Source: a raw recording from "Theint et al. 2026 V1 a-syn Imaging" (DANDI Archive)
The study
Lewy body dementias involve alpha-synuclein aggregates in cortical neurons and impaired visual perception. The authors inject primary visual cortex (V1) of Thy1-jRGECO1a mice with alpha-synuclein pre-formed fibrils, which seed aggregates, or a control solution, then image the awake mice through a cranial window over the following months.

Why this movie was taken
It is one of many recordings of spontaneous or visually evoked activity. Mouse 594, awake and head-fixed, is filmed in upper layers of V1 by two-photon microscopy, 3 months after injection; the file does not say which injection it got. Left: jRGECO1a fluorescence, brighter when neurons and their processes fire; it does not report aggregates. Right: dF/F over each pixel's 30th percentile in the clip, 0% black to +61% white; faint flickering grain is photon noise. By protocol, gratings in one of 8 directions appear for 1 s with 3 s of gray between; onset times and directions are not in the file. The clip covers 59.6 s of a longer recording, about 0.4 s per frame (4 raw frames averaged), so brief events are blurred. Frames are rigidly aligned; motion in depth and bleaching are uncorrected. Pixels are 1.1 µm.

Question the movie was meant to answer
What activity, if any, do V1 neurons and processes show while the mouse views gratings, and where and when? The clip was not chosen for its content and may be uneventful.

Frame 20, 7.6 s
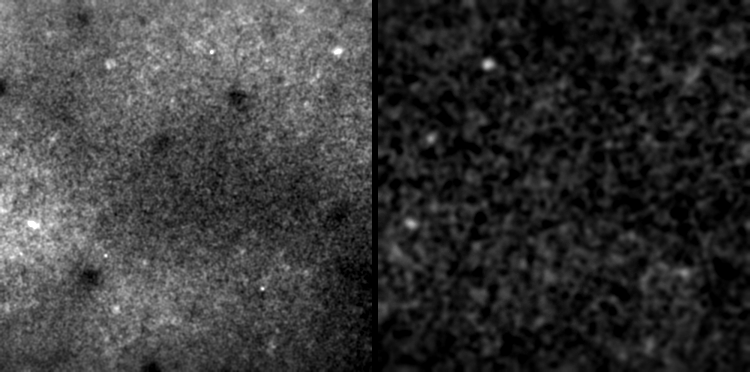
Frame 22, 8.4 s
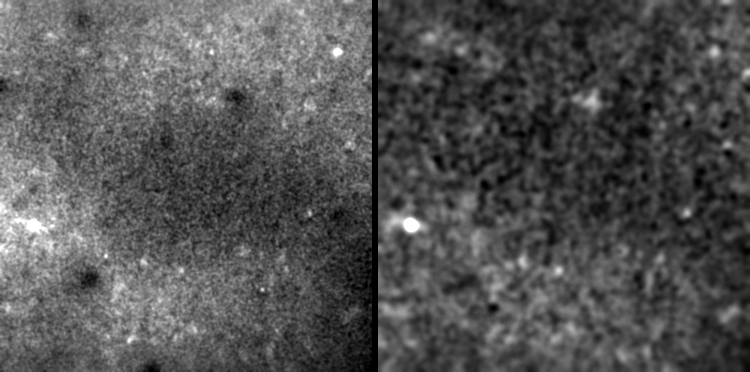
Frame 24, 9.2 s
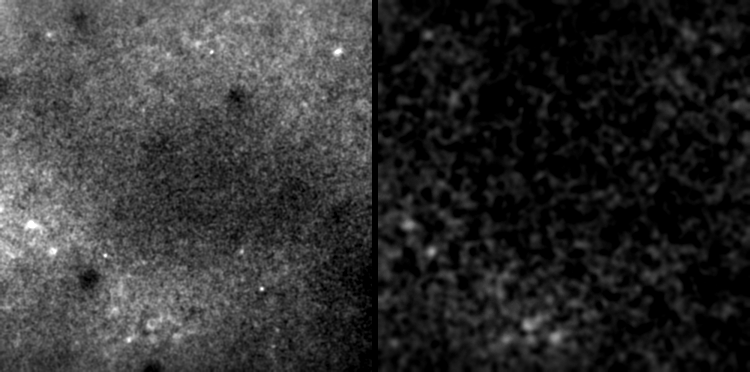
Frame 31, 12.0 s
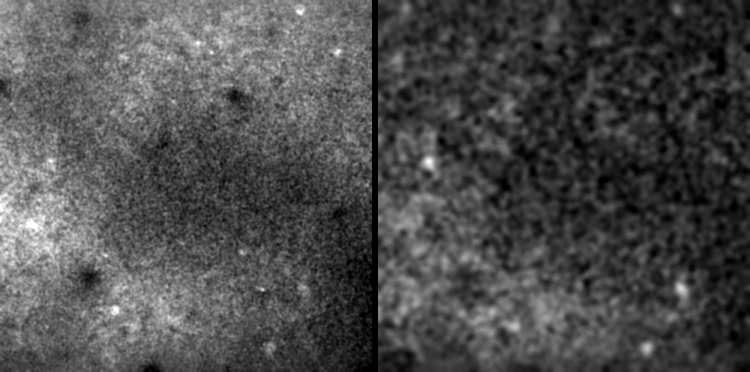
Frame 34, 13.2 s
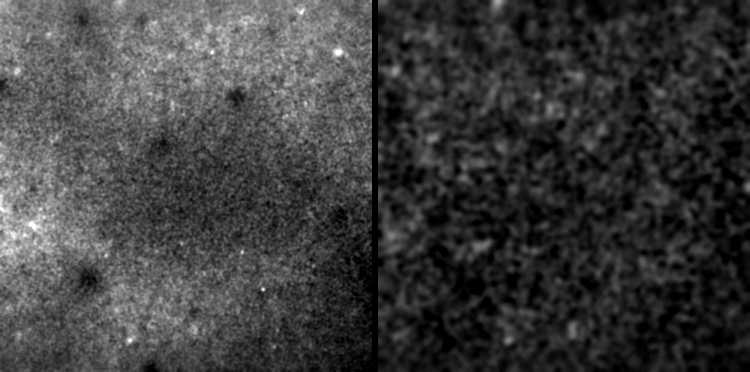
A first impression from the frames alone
A cell that appears as a dark hole while the surrounding neuropil is driven: candidate grating-suppressed neuron. Seen: at 8.4 and 16.8 s the burster's exact position is a small dark spot inside raised neuropil. Its signal is therefore at or below its own 30th percentile, although out-of-focus neuropil should add signal there. Across the clip only 5 of its 39 strongly active frames fall in the first 1.2 s of the 4 s cycle, against 12 of 12 for the left-margin cell. Its firing often stops as the shared rise develops (16, 28, 44 and 56 s). Established: V1 contains suppressed-by-contrast cells and cells active on gray screens. Inference: the cell loses spikes during gratings and is not simply undriven. Caveats: a frequently active cell has a raised 30th percentile, which deepens the hole, and the injection status is unknown, so no disease link can be made.

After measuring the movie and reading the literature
Bursting visual neuron goes quiet as neighbours brighten
In an awake mouse's visual cortex, one often-active neuron tends to go quiet just as or just after the surrounding tissue brightens every 4 seconds, probably around each moving grating; the dark hole seen in the movie is ordinary silence exaggerated by how the picture was normalised.

The test this claim needs, averages aligned to logged gratings with blanks, cannot be run: onsets are not in the file. The nearest substitute, comparing raw fluorescence inside and outside the field's own rise (phases 1-3 of each 10-frame cycle), is not significant for this cell (p=0.06-0.075).

A neuron near the lower-left vessel fires in strong, irregular bursts. While the field brightens it is often quiet, and in the dF/F panel it is a dark hole. The hole is real in the pixels at frames 22 and 42 and weaker at 43, but is less than it seems. The cell is brighter than its surroundings even then (234 against 204 at frame 22) and sits at its usual floor. Because it fires so often, its 30th percentile lies well above that floor, and its brighter resting level dilutes added neuropil light. With a 5th-percentile baseline its dF/F turns positive, though lower than the ring. The hole shows silence, not active dimming.

The timing carries the biology. The field rise is locked to 4 s (p=0.008), taken as the grating by inference. One frame later, at phases 2-4, the cell holds 4 of its 44 strongly active frames, and is lower than in later gray in 13 of 14 cycles. A scan over windows gives p=0.014-0.023 raw; only the 10-frame period among nine is significant; none of 11 high frames at phases 0-1 is still high two frames later, against 18 of 34 elsewhere. Against it: bursts' onsets are not locked, several cycles break the rule, and the raw p fails correction for 80 sites.

Six of 80 sites share this phase after neuropil correction, four at p<.01 raw. Only the cell at 335,51 also passes in the field's own window. Background sites give 3 of 80 corrected dips, at other phases, and 0 raw; stable spots give 0 of 6. Black-screen movies give 0 of 240. One other grating movie partly repeats the kind of cell; the second does not clearly.

Part of the shared rise is seen over vessels and the dim corner, so monitor light or scatter may contribute; that cannot darken a cell, and subtracting it leaves the dip.

Best reading, about 55%: firing that falls around each grating and returns in gray. Suppression, lost gray-driven excitation, rebound and arousal are not separated. Suppressed-by-contrast neurons are long known at 1-5% (PMC7591255), so little is new. The source paper could not be opened, and unknown injection status allows no disease link.

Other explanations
1. Percentile baseline makes the hole: about 95% likely as the main cause of its depth. It cannot make the raw-fluorescence timing.
2. Chance match of irregular bursts to a 4 s cycle: about 20%. For: chosen by eye, raw p 0.014-0.023, about 15 cycles, clear exceptions (frames 31, 61, 64, 83-84, 90). Against: only the 10-frame period is significant; 6/80 sites share the phase; 0/240 in black-screen movies.
3. Rebound after gratings or arousal locked to the cycle: about 15%; needs the log, running and pupil data.
4. Neuropil subtraction: under 5% for the burster, which dips at every coefficient from 0 to 0.9 at the same phase (p=0.014 to 0.005). Live for weaker sites: 3/80 background sites without cells give corrected dips (none at phases 2-4), 0/80 raw.
5. Movement in depth at the stimulus: about 3%. 0/6 stable spots show a dip (p=0.08-0.74); raw depth was not measured.
6. Monitor light or scatter in the field rise: partly live, since vessels and the dim corner also rise by 4-11 units. It would brighten, not dim, the cell; subtracting the darkest region leaves the dip (p=0.009).
7. Alpha-synuclein effect: not testable, injection unknown.

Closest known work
Nearest, PMC7591255 (opened, passages): calcium imaging of mouse V1 with gratings in 8 directions. It says 1-5% of neurons have long been reported as suppressed by all stimuli (suppressed-by-contrast), identifies VIP neurons as a major source, and reports low-contrast-preferring pyramidal cells in layer 2/3. Same: mouse V1, calcium imaging, gratings, activity below gray. Differs: GCaMP6f, contrast varied, logged trials and blanks; here Thy1-jRGECO1a, so VIP identity is unlikely (established knowledge of the promoter). It cites de Vries et al. 2020, not opened. Left as new: one candidate cell in this dataset, with no new principle.
PMC8643497 (opened, passages): cortical imaging in a fibril-seeded mouse; the passages returned contain no grating-suppressed cells.
PMC5289925 (abstract only): surround suppression followed over days in mouse V1; a possible mechanism, a different measurement.

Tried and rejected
Vessel or alignment edge: rejected. Fluorescence below the silent floor: rejected. Stimulus-locked focus loss: not seen in 6 static spots. Slow decline: detrended in the surveys; dip in both halves (7/7 and 6/7 cycles). First-harmonic test: burster p=0.014. Burst-onset timing: not significant. Field-window raw test: not significant. Site 56,270, first counted among seven dip sites, is brighter in the field window (+22 units), so the anti-phase count is six. Cell at 32,223 is not the 12/12 cell; 11,236 is. Repeat at the same relative phase in rec_16235862: not clear. Could processing make it? The normalised panel makes the hole; the raw-fluorescence timing cannot come from the percentile. Averaging 4 raw frames gives 10 frames per 4 s cycle and blurs onsets by 0.4 s; it cannot create a 4 s lock. Display clipping near 357 units caps bursts, not troughs. The excerpt (600 of 1500 raw frames) limits the test to about 15 cycles, so chance remains.

